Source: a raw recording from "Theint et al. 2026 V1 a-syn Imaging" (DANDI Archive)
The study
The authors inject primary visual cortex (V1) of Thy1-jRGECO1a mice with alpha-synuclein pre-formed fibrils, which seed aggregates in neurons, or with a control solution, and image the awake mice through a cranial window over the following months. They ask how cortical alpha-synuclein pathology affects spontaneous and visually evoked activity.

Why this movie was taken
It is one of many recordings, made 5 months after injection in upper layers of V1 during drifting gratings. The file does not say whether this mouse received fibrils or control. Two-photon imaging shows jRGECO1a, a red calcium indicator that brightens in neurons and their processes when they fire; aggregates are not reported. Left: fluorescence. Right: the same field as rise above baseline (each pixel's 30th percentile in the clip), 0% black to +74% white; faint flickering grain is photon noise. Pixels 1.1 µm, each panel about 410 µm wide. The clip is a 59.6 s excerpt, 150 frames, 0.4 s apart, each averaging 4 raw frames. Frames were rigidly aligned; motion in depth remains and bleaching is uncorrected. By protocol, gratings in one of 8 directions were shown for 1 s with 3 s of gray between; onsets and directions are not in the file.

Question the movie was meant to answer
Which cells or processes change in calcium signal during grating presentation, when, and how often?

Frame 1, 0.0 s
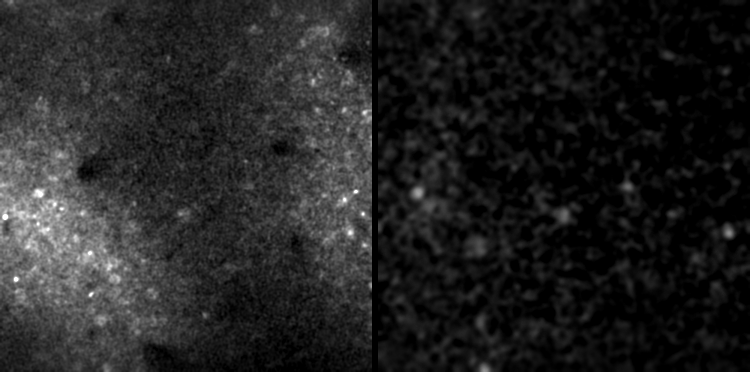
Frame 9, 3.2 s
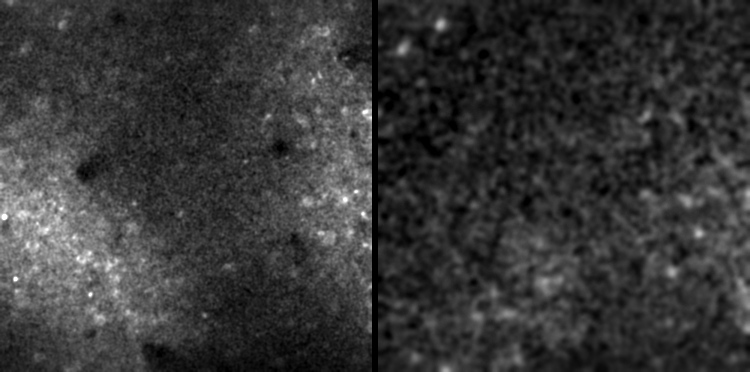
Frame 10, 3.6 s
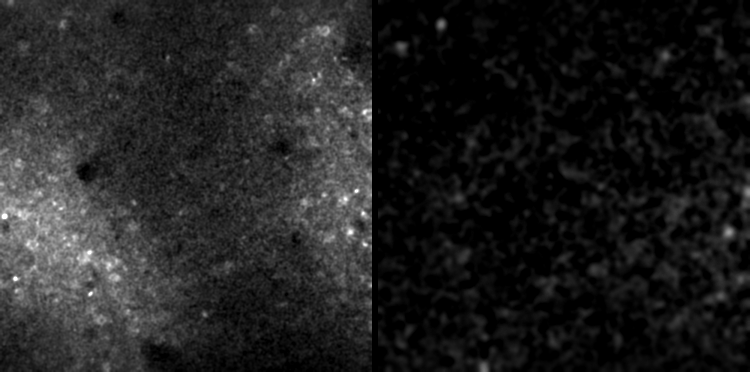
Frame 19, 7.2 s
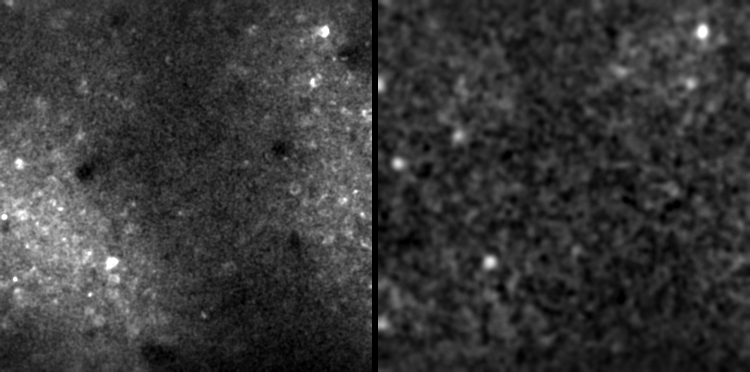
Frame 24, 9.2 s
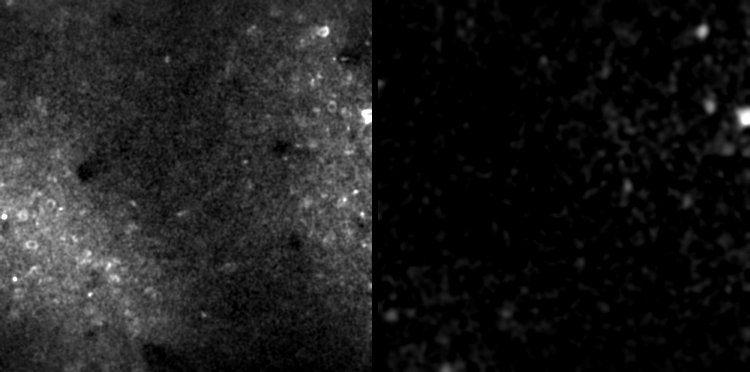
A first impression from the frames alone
Neuropil calcium ramps up through gray and falls to a trough around the end of each probable grating. Seen: the haze tends to peak just before the right-edge neuron's onset and is lowest 0.8-1.6 s after it (16.8, 24.8-25.2, 40.8, 44.8-45.2, 53.2 s). Steady puncta keep their contrast and somata stay sharp. Known: gratings usually drive V1 and can also recruit inhibition. Inference: stimulus-locked suppression of ongoing input, or a build-up that anticipates a fixed 4 s rhythm. Two rivals are not excluded by the puncta test. Monitor light leaking into the detector would add an even offset and leave absolute puncta contrast unchanged. Blood volume changes could also darken tissue. A leak should give a flat gray plateau, however, not the regional ramps seen here.

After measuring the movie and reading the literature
Background brain signal dips after probable gratings
In one mouse watching stripes on a fixed 4-second rhythm, the diffuse calcium glow between visual-cortex cells jumped briefly near the probable start of the stimulus and then sank by about 4% in 12 of 15 cycles, but it did not build up steadily through the gray gap, and two other mice did not clearly show the dip.

Between the cell bodies of visual cortex lies a haze of calcium signal from dendrites and axons. The first reader saw it climb through each gray gap and collapse around the end of each probable grating. Onset times were not recorded, so neither the exact order nor the cause can be tested; only the rhythm and shape can.

The rhythm is real. Haze repeats at exactly 4.0 s, the protocol's cycle (shuffle p=0.0004). With phases chosen on half the cycles and measured on the other half, the trough is -4.4 +/- 1.4% in 12 of 15 cycles and the peak +5.7 +/- 1.1% in 14 of 15. Neither black-screen movie has it, including this mouse at the same age.

The shape differs from the description. A neuron at the right edge is active at the same phase in 15 of 15 cycles. One frame before its peak the whole field brightens; then brightness survives mainly in the patch around that neuron; then the whole field dips and rebounds within 0.4 s. Between rebound and jump the haze is flat (0.1 +/- 1.4 %/s), so there is no ramp. Against regularity, the dip lies below that flat stretch in only 10 of 14 cycles and shrinks to -1.7 +/- 1.8% without the five deepest; the cycle carries 28% of haze variance.

The other gratings movies carry some 4 s lock, but the trough recurs only in the same mouse at 1 month, where cross-validation is marginal (p=0.064) and no peak precedes the cell. Mice 698 and 408 show none (p=0.56 each).

The simplest reading is an evoked response followed by withdrawal of ongoing activity. The mechanism is inference. Haemodynamic occlusion, which lowers even GFP signals during gratings (PMC12119086), should dim puncta; 20 unsaturated puncta do not follow the haze (slope -0.28 +/- 0.06), though the negative slope shows that measure is imperfect. Monitor light fails on lumens and regional maps, and lateral shift has no 4 s cycle. Running and pupil are unknown.

Processing is an unlikely source: averaging four frames limits timing to 0.4 s, the excerpt gives only 15 cycles, and display clipping compresses lumen troughs and bright puncta, but none of these makes a 4 s rhythm that black-screen movies lack.

Evoked neuropil responses are known (PMC5519560), as is recovery between stimuli without prediction (PMC13496207). What remains is a dip and rebound in one mouse. The source preprint could not be read, and treatment is unknown, so nothing follows about alpha-synuclein.

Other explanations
1. Haemodynamic occlusion making the dip (about 15%). For: PMC12119086 finds that gratings lower two-photon GFP fluorescence in V1. Against: occlusion should dim puncta in proportion (slope +1). Twenty unsaturated puncta give -0.28 +/- 0.06, with 0 of 20 above 0.5; cycle-locked slope -0.08 +/- 0.23. The dip recovers within 0.4 s. Weakness: puncta are noisy (cv 0.16-0.24), negative slopes show the measure has other errors (as low as -1.45 in a black-screen movie where contrast drops out), and in-plane structure was slightly lower at deep troughs (0.89-0.97, slope 0.29). A partial share stays open.
2. Anticipatory or gray-period build-up (about 5%). For: the jump leads the clock neuron by one frame. Against: slope zero from 1.6 to 2.8 s.
3. Spontaneous or arousal/running changes partly in phase (about 8%). For: most haze variance is not locked. Against: shuffle and cross-validation. Movement evoked by the gratings is not testable.
4. Monitor leak (<5%). For: exact lock; a fitted additive term also cycles at 4 s. Against: dark blocks move 0.50 of the haze (0.60 expected from tissue, 1.0 from leak); lumens rise 1.9 and 2.2 units against 5.0 and 4.7 around them; regional maps; a lumen in mouse 698 is spared. Lumens lie near the display floor, so their troughs are clipped.
5. Motion (<5%). Residual lateral shift has no 4 s cycle (p=0.49) and no relation to haze (r=-0.03); image correlation p=0.12. Depth motion is tested only by these indirect measures.

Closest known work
Nearest: PMC5519560 (opened, passages). Neuropil in layer 2/3 of mouse V1 responds strongly to gratings and is coherent across the surface. Same: evoked, widespread neuropil signal. Differs: OGB/GCaMP6s; no post-stimulus dip in the passages read. What is left as new is only the dip and rebound after the response, in one mouse.
PMC13496207 (opened, passages): cells inhibited by passive audio-visual stimuli ramp up between stimuli, attributed to relaxation and not prediction. Same: fall then recovery before the next stimulus. Differs: single cells, PM and PPC, shorter gaps.
PMC12119086 (opened, passages): gratings lower GFP fluorescence in V1 by haemodynamic occlusion. Same: grating-locked fall. Differs: activity-independent fluorophore; no puncta test like ours seen.
PMC10849505 (opened, passages): some V1 cells ramp in gray, already before training. Differs: cells, not neuropil.
PMC7092962 (opened, passages): vessel fluorescence as an estimate of out-of-focus neuropil (C 0.35-0.72), in line with lumens weakly following neuropil.
PMC8643497 (not opened; abstract opening only): alpha-synuclein and cortical circuit dysfunction.

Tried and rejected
Additive (leak) reading: the frame-wise intercept had a clean 4 s cycle in three gratings movies, at first suggesting monitor light; its maps are local and spare a lumen, so it is read as a regional response.
The reader's puncta test: the four steadiest puncta are display-saturated in 57-100% of frames; replaced by 20 unsaturated ones.
An upper right-edge neuron near (365,112) is not clock-like.
Trough tests on phases chosen from the same data are partly circular; replaced by cross-validation.
Absolute grating onset could not be derived from raw frame numbers, as recording starts are not known to be synchronised.
Correction to my first draft: a mistyped identifier in the source-paper field was removed.

